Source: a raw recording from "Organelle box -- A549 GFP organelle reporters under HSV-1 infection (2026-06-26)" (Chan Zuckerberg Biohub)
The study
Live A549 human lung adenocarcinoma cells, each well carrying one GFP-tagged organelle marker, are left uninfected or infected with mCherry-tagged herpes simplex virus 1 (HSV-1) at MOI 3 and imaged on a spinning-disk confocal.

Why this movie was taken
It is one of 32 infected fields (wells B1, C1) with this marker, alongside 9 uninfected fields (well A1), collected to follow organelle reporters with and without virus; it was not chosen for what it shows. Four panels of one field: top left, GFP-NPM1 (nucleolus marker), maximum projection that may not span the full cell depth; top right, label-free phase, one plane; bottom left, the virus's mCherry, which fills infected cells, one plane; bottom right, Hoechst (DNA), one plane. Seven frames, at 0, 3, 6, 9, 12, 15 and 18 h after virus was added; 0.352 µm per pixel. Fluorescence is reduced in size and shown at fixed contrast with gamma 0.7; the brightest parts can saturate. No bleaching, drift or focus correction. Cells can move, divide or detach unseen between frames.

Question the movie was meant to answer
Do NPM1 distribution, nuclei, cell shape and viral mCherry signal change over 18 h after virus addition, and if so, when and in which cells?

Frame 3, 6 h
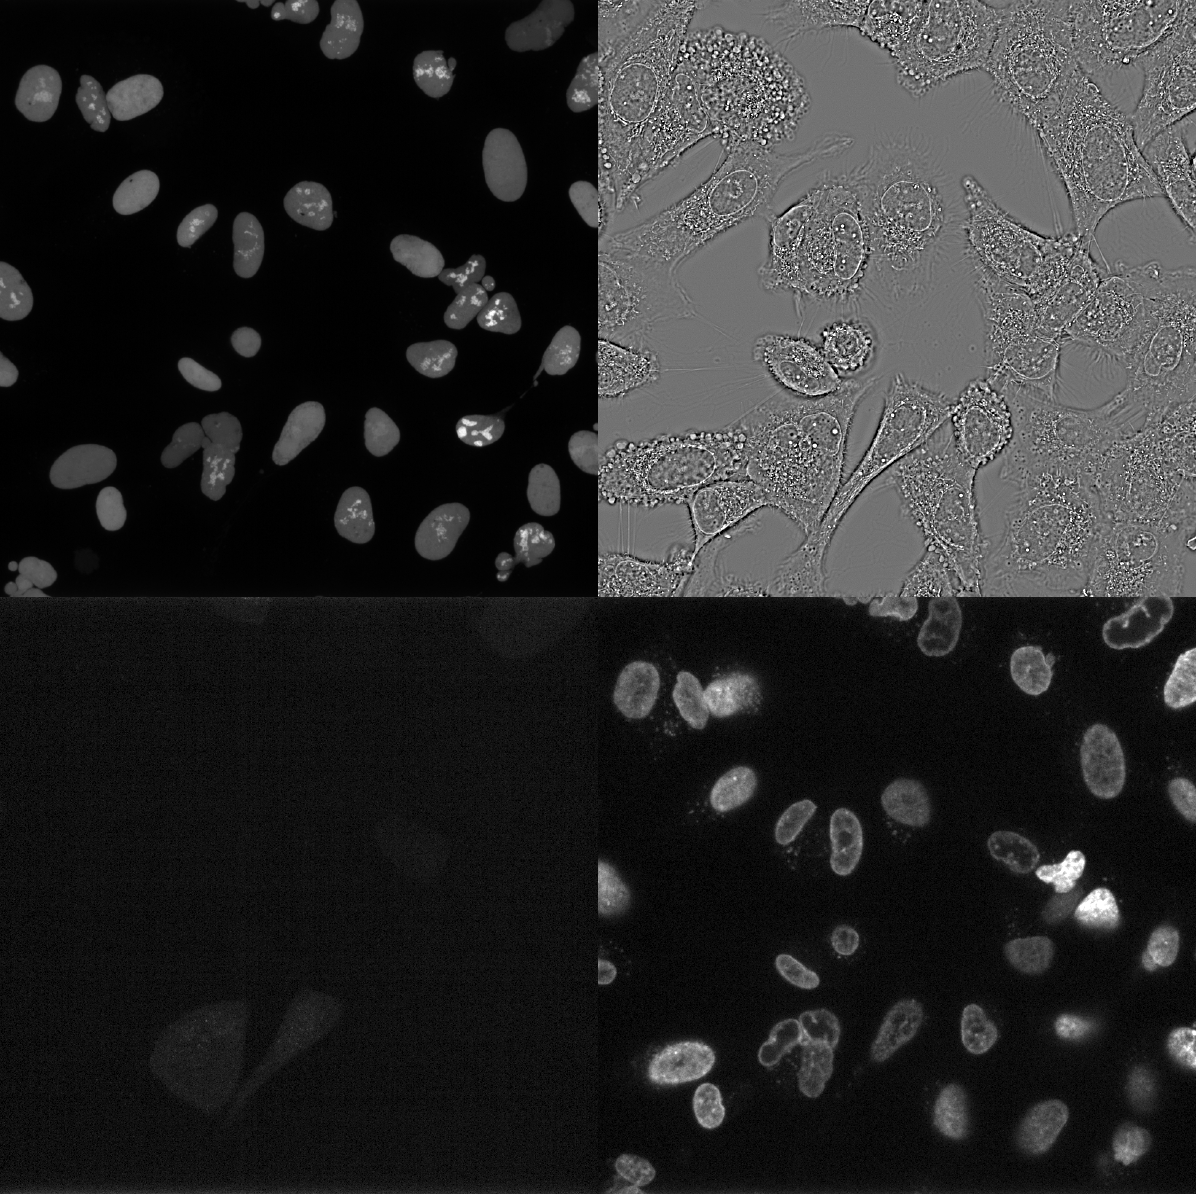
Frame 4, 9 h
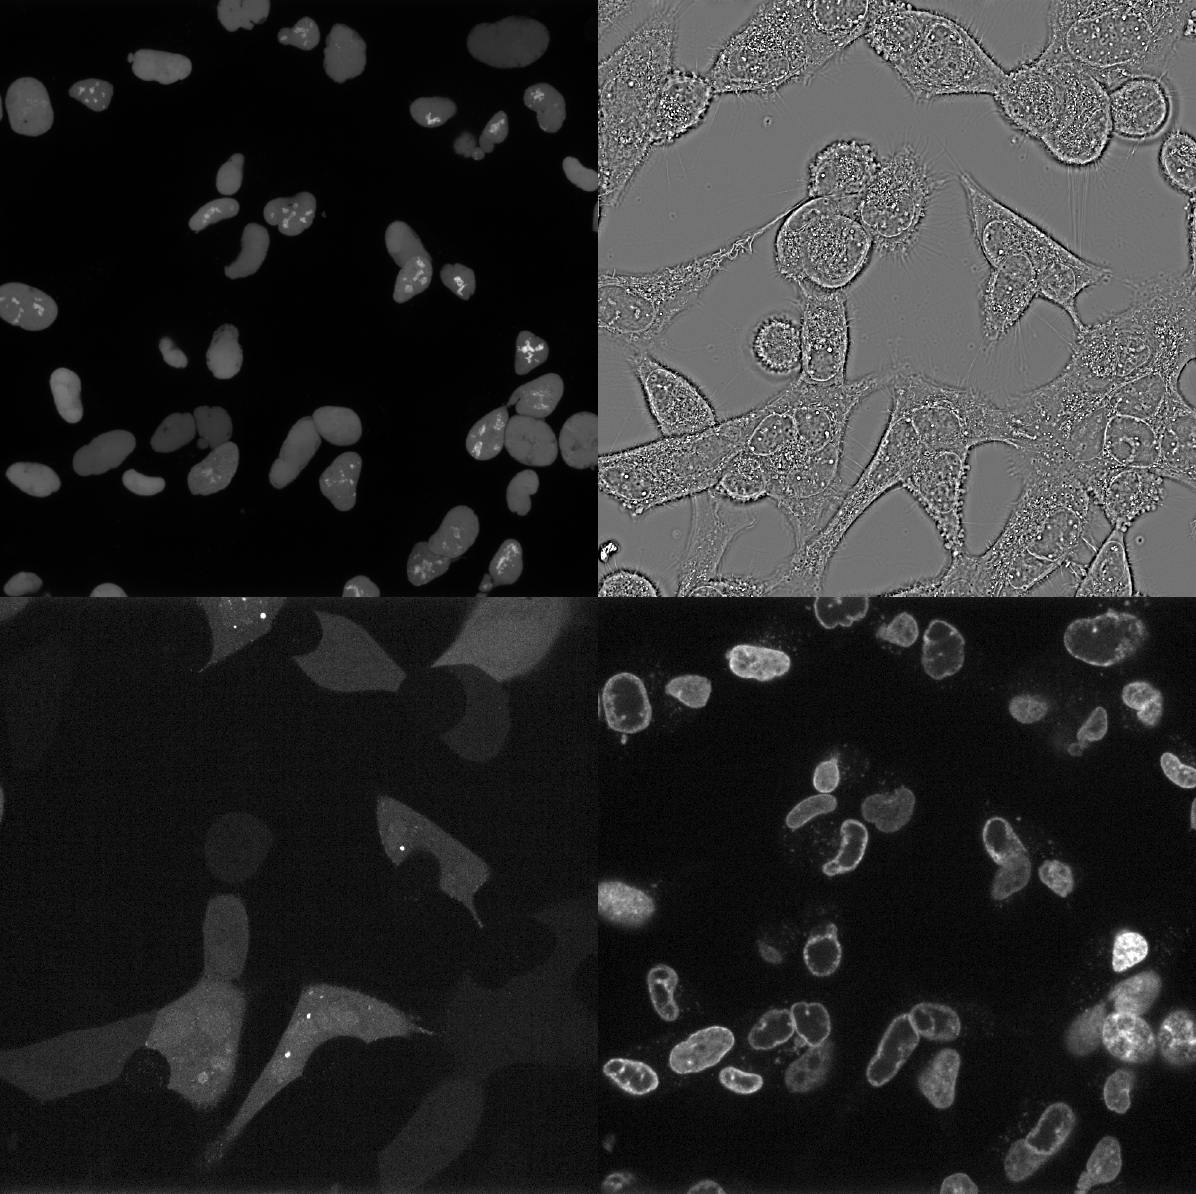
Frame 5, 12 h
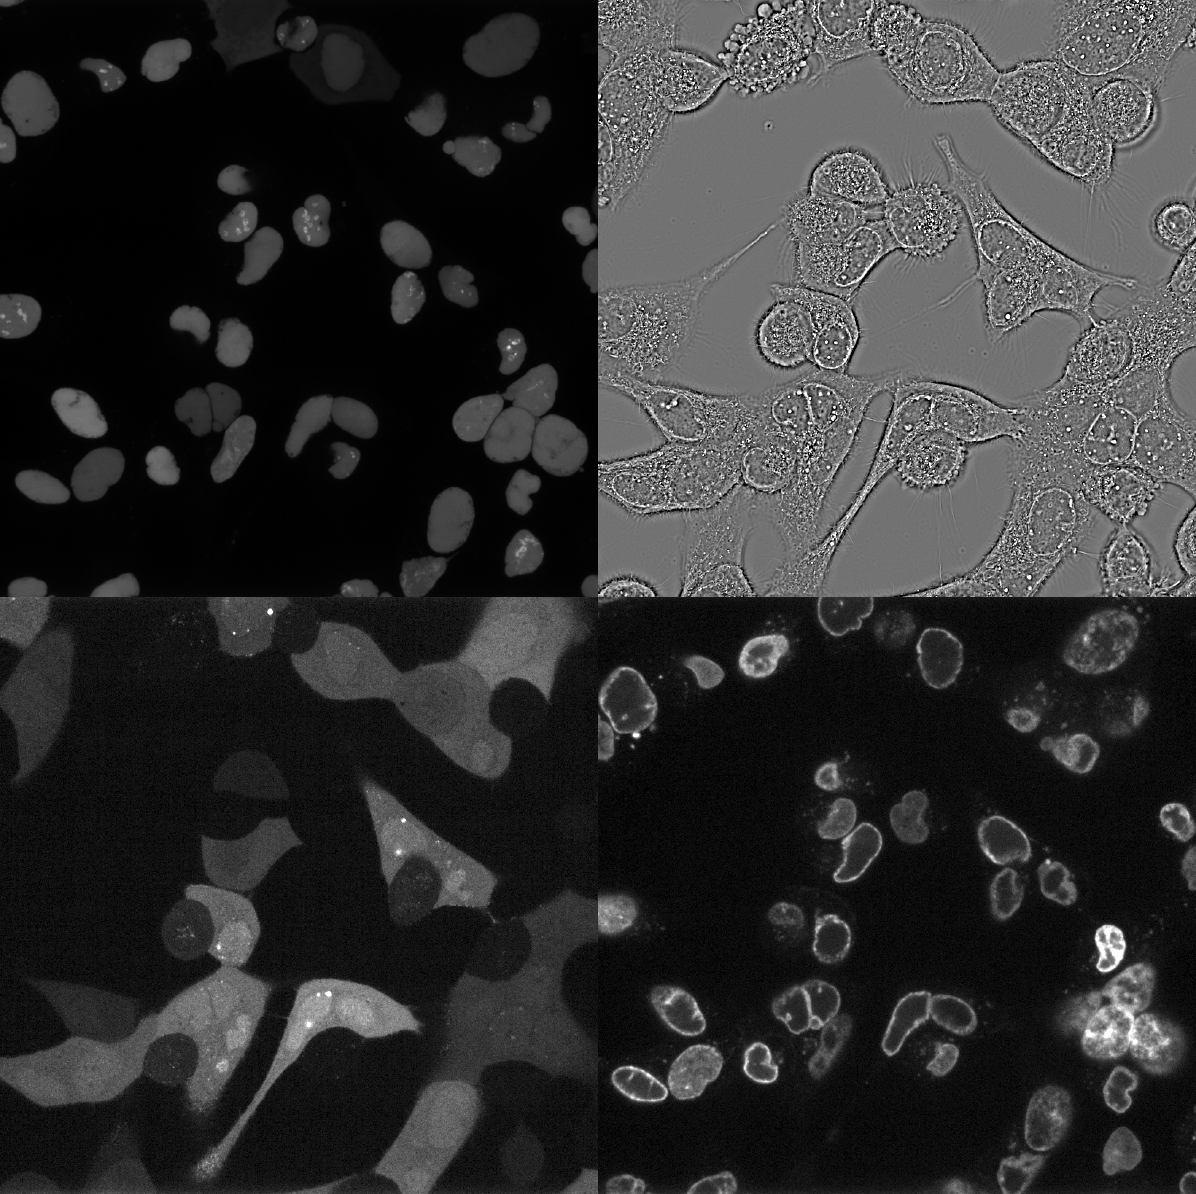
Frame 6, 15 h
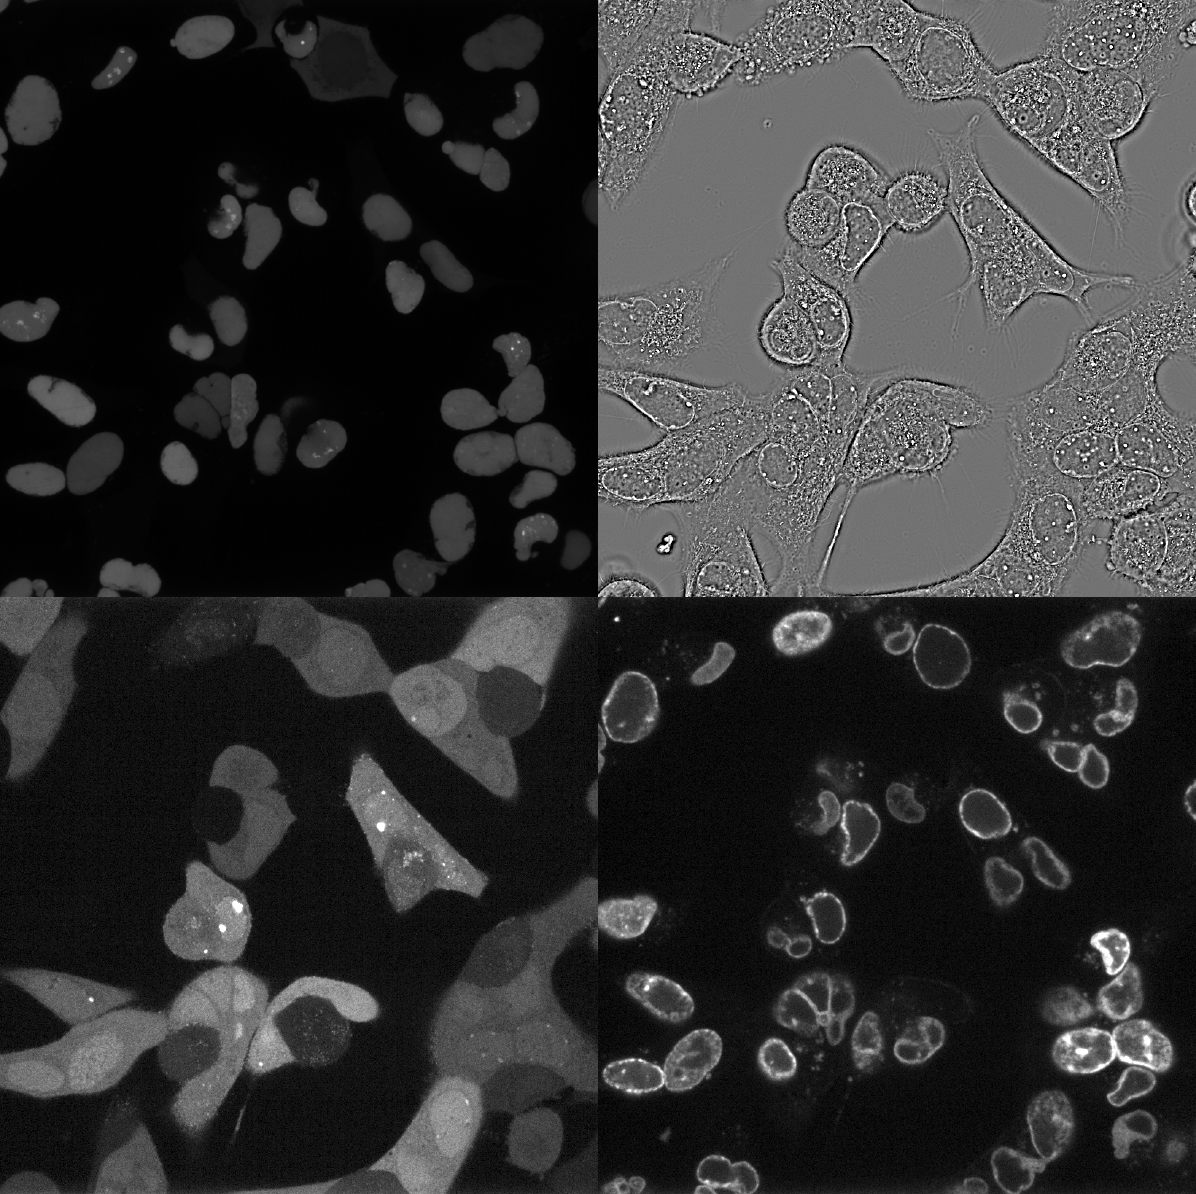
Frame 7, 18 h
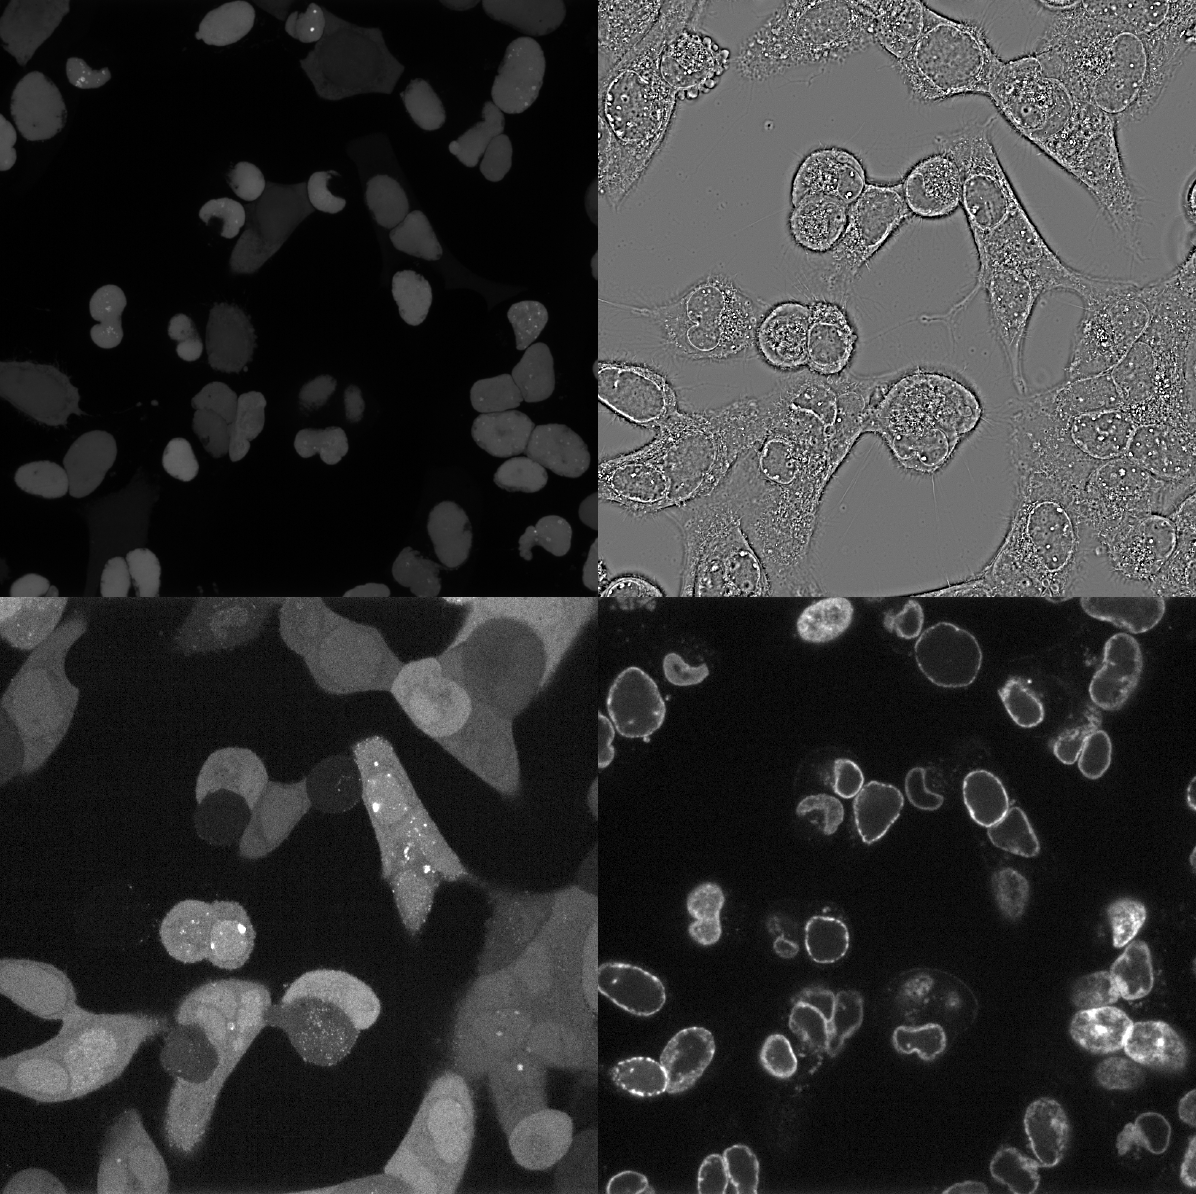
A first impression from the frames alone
NPM1 gradient inverts: the swollen hollow nucleus becomes NPM1-poorer than its cytoplasm. Frames: at 12 h GFP-NPM1 already fills the cytoplasm, but the nucleus is still brighter. By 15 h the nucleus is dimmer than the cytoplasm, while its Hoechst rim stays nearly continuous and encloses about 40% more area; it swells further by 18 h. Established: NPM1 is normally nuclear and shuttles, and HSV-1 alters lamina and pores in other work. Inference: passive leakage should equalise the two compartments, so inversion suggests exclusion from the nuclear interior, cytoplasmic retention or biased export. Most other hollow nuclei stay NPM1-filled, so a large replication compartment alone is not enough. Thickness is a competing explanation, because GFP is a projection and a nucleus may displace cytoplasm above and below it.

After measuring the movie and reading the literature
Nucleolar protein leaves infected nuclei, sometimes overshooting
In some herpes-infected cells the nuclear protein NPM1 spreads through the whole cell while the DNA rim of the nucleus still looks whole, and in 5 of 13 such cells measured the nucleus ended up clearly poorer in NPM1 than the cytoplasm, for reasons these images cannot settle.

The tests that would decide the cause, single-plane GFP, an inert NLS reporter, an export block and an envelope marker, cannot be run on these frames. What follows separates what is seen from what is inferred.

NPM1 normally sits in nucleoli and nucleoplasm. In the upper-edge cell it is wholly nuclear at 9 h. By 12 h it fills the cytoplasm at a third of the nuclear level. At 15 h the nucleus is poorer than its cytoplasm, N/C 0.69 with 7 of 7 octants below 1 (0.76 with a narrower ring); at 18 h the ratio is 0.86 to 1.0. The reader's inversion is real in the image but has largely faded by 18 h. The Hoechst rim stays continuous and its area grows about 40% from 12 to 15 h. Whole-cell GFP falls only 13%, so most of the protein moved.

It is not unique, and not universal. Of 13 hand-picked leaked cells in four infected movies, 5 reach N/C of 0.8 or less; only two of these, A and G, are whole and cleanly measured. G follows the same course: nuclear at 9 h, then 0.64, 0.71-0.76, 0.96-1.00. The other eight lie at 0.92-1.29. No prevalence can be given. In two uninfected movies diffuse GFP belonged to cells with condensed chromosomes or to paired probable daughters with bright nuclei, apart from one unclassifiable edge patch.

Could the projection make it? A maximum projection takes the brightest plane, so cytoplasm above or below should hide an inversion rather than make one; in A, mCherry stays at 1.20-1.28 while GFP falls from 3.0 to 0.69. But the stack depth is unknown, mCherry is a single plane and a rough comparison, and the inverted cells are spread or polygonal whereas rounded ones are not inverted. Three spread cells are near 1, so shape alone is not enough. I leave geometry at 20-25%.

Swelling alone is unlikely: cell A keeps swelling while its ratio recovers. Mitosis is unlikely in A and G, which keep one rimmed nucleus.

The best account, inferred, is loss of nuclear confinement through a weakened barrier or import, with a temporary preference for cytoplasm. NPM1-specific export or cytoplasmic binding remains a close rival. Leakage alone predicts equality, which is where most leaked cells are found.

The nearest paper opened, PMC3019417, reports HSV-1 redistribution of NPM1 involving UL24; PMC6584977 reports pore and envelope impairment. What may be new is only the brief cytoplasmic excess, cleanly followed in two cells. Ten searches did not find it; the fuller 2011 UL24 paper was not opened.

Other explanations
1. Geometry or projection, about 20-25%. FOR: GFP is a maximum projection of unknown depth; mCherry is one plane; the five inverted cells are spread or polygonal, while the four rounded ones (D, H, I, M; 0.92-1.29) are not clearly inverted. AGAINST: a maximum, unlike a sum, is not lowered by cytoplasm above or below the nucleus; A passes from 3.0 to 0.69 while mCherry stays 1.20-1.28; spread cells C, E, K are near 1 (0.95-1.04), so spread shape alone does not give it. A stack missing the nucleus's middle, or out-of-focus haze, could still bias it.
2. NPM1-specific export or cytoplasmic retention with a working barrier, about 35%. FOR: gives N/C below 1 directly; NPM1 shuttles (PMC11312075, passages). AGAINST: the return toward 1 needs another step. Not excluded.
3. Mitotic envelope breakdown, under 5% in A and G. FOR: it spreads GFP in uninfected cells. AGAINST: one rimmed nucleus at every frame, no condensed chromosomes or daughters; a passage wholly between frames is unlikely.
4. Dilution by swelling alone, under 10%. FOR: A grows 40% as it inverts. AGAINST: cytoplasm gains GFP; mCherry is not diluted; A grows on to 18 h while its ratio rises.
5. New GFP-NPM1 failing import as main source, about 10%. AGAINST: nuclear signal falls as cytoplasm rises and total does not grow.
6. Plasma-membrane lysis, under 5%: mCherry is kept in A and G.
7. Bleaching or focus drift, under 5%: neither creates new cytoplasmic GFP.

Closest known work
Nearest opened: PMC3019417 (short abstract, read whole). Same virus and protein: HSV-1 redistributes B23/NPM1 and UL24 is involved. It describes no cytoplasmic inversion or live time course. Left as possibly new: the transient cytoplasm-over-nucleus stage, cleanly followed in 2 cells.
PMC6584977 (opened, passages): impaired pores, enlarged nuclear surface and envelope impairment in HSV-1-infected Vero cells, reduced without Us3; about capsids, not NPM1.
PMC10535440 (opened, passages): UL24 shuttles and drives B23 redistribution; cites Lymberopoulos 2011 in Virology, not opened, which could already describe more.
PMC5378911 (opened, passages): larger nuclei and marginal chromatin; matches the hollow swollen nuclei only.
PMC7575006 (abstract opening only): NPM1 reaches nucleoplasm and cytoplasm in circovirus infection.
PMC5923502 (abstract opening only): nucleolar NOP53 goes to the cytoplasm in HSV-1.
PMC4704560 (abstract opening only): HSV-1 US11 binds NPM1.
PMC8706699 (opened, word search only) and PMC11312075 (opened, passages): no such observation in what was returned.

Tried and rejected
Results against the reading, all from the rim-based measure of a check unless noted: C 0.95, D 1.14, E 1.04, I 0.92, K 1.04, M 1.00, O 0.92 at 18 h and H 1.08, 1.29, 1.23 at 12, 15, 18 h are not clearly inverted. O changed from 0.77 to 0.92 with another ring, so it is no longer counted; its mCherry is 0.86-1.00. Q changed from 1.17 and 1.51 (contaminated ring) to 0.93 and 0.78; it is counted but weak. G at 18 h has only 3 of 7 octants below 1. mCherry ratios vary with ring and neighbours (1.00-1.83 in leaked cells), so mCherry is a rough check only.
Whole-field automatic N/C: masks failed on hollow nuclei (A 6.16 at 15 h against 0.69), not used for prevalence; so the uninfected negative rests mainly on viewing. It gave 0.87 in an uninfected cell with condensed chromosomes, so a mild deficit also occurs in mitosis.
Diffuse-component list mixes dim nuclei with leaked cells; not used for counts.

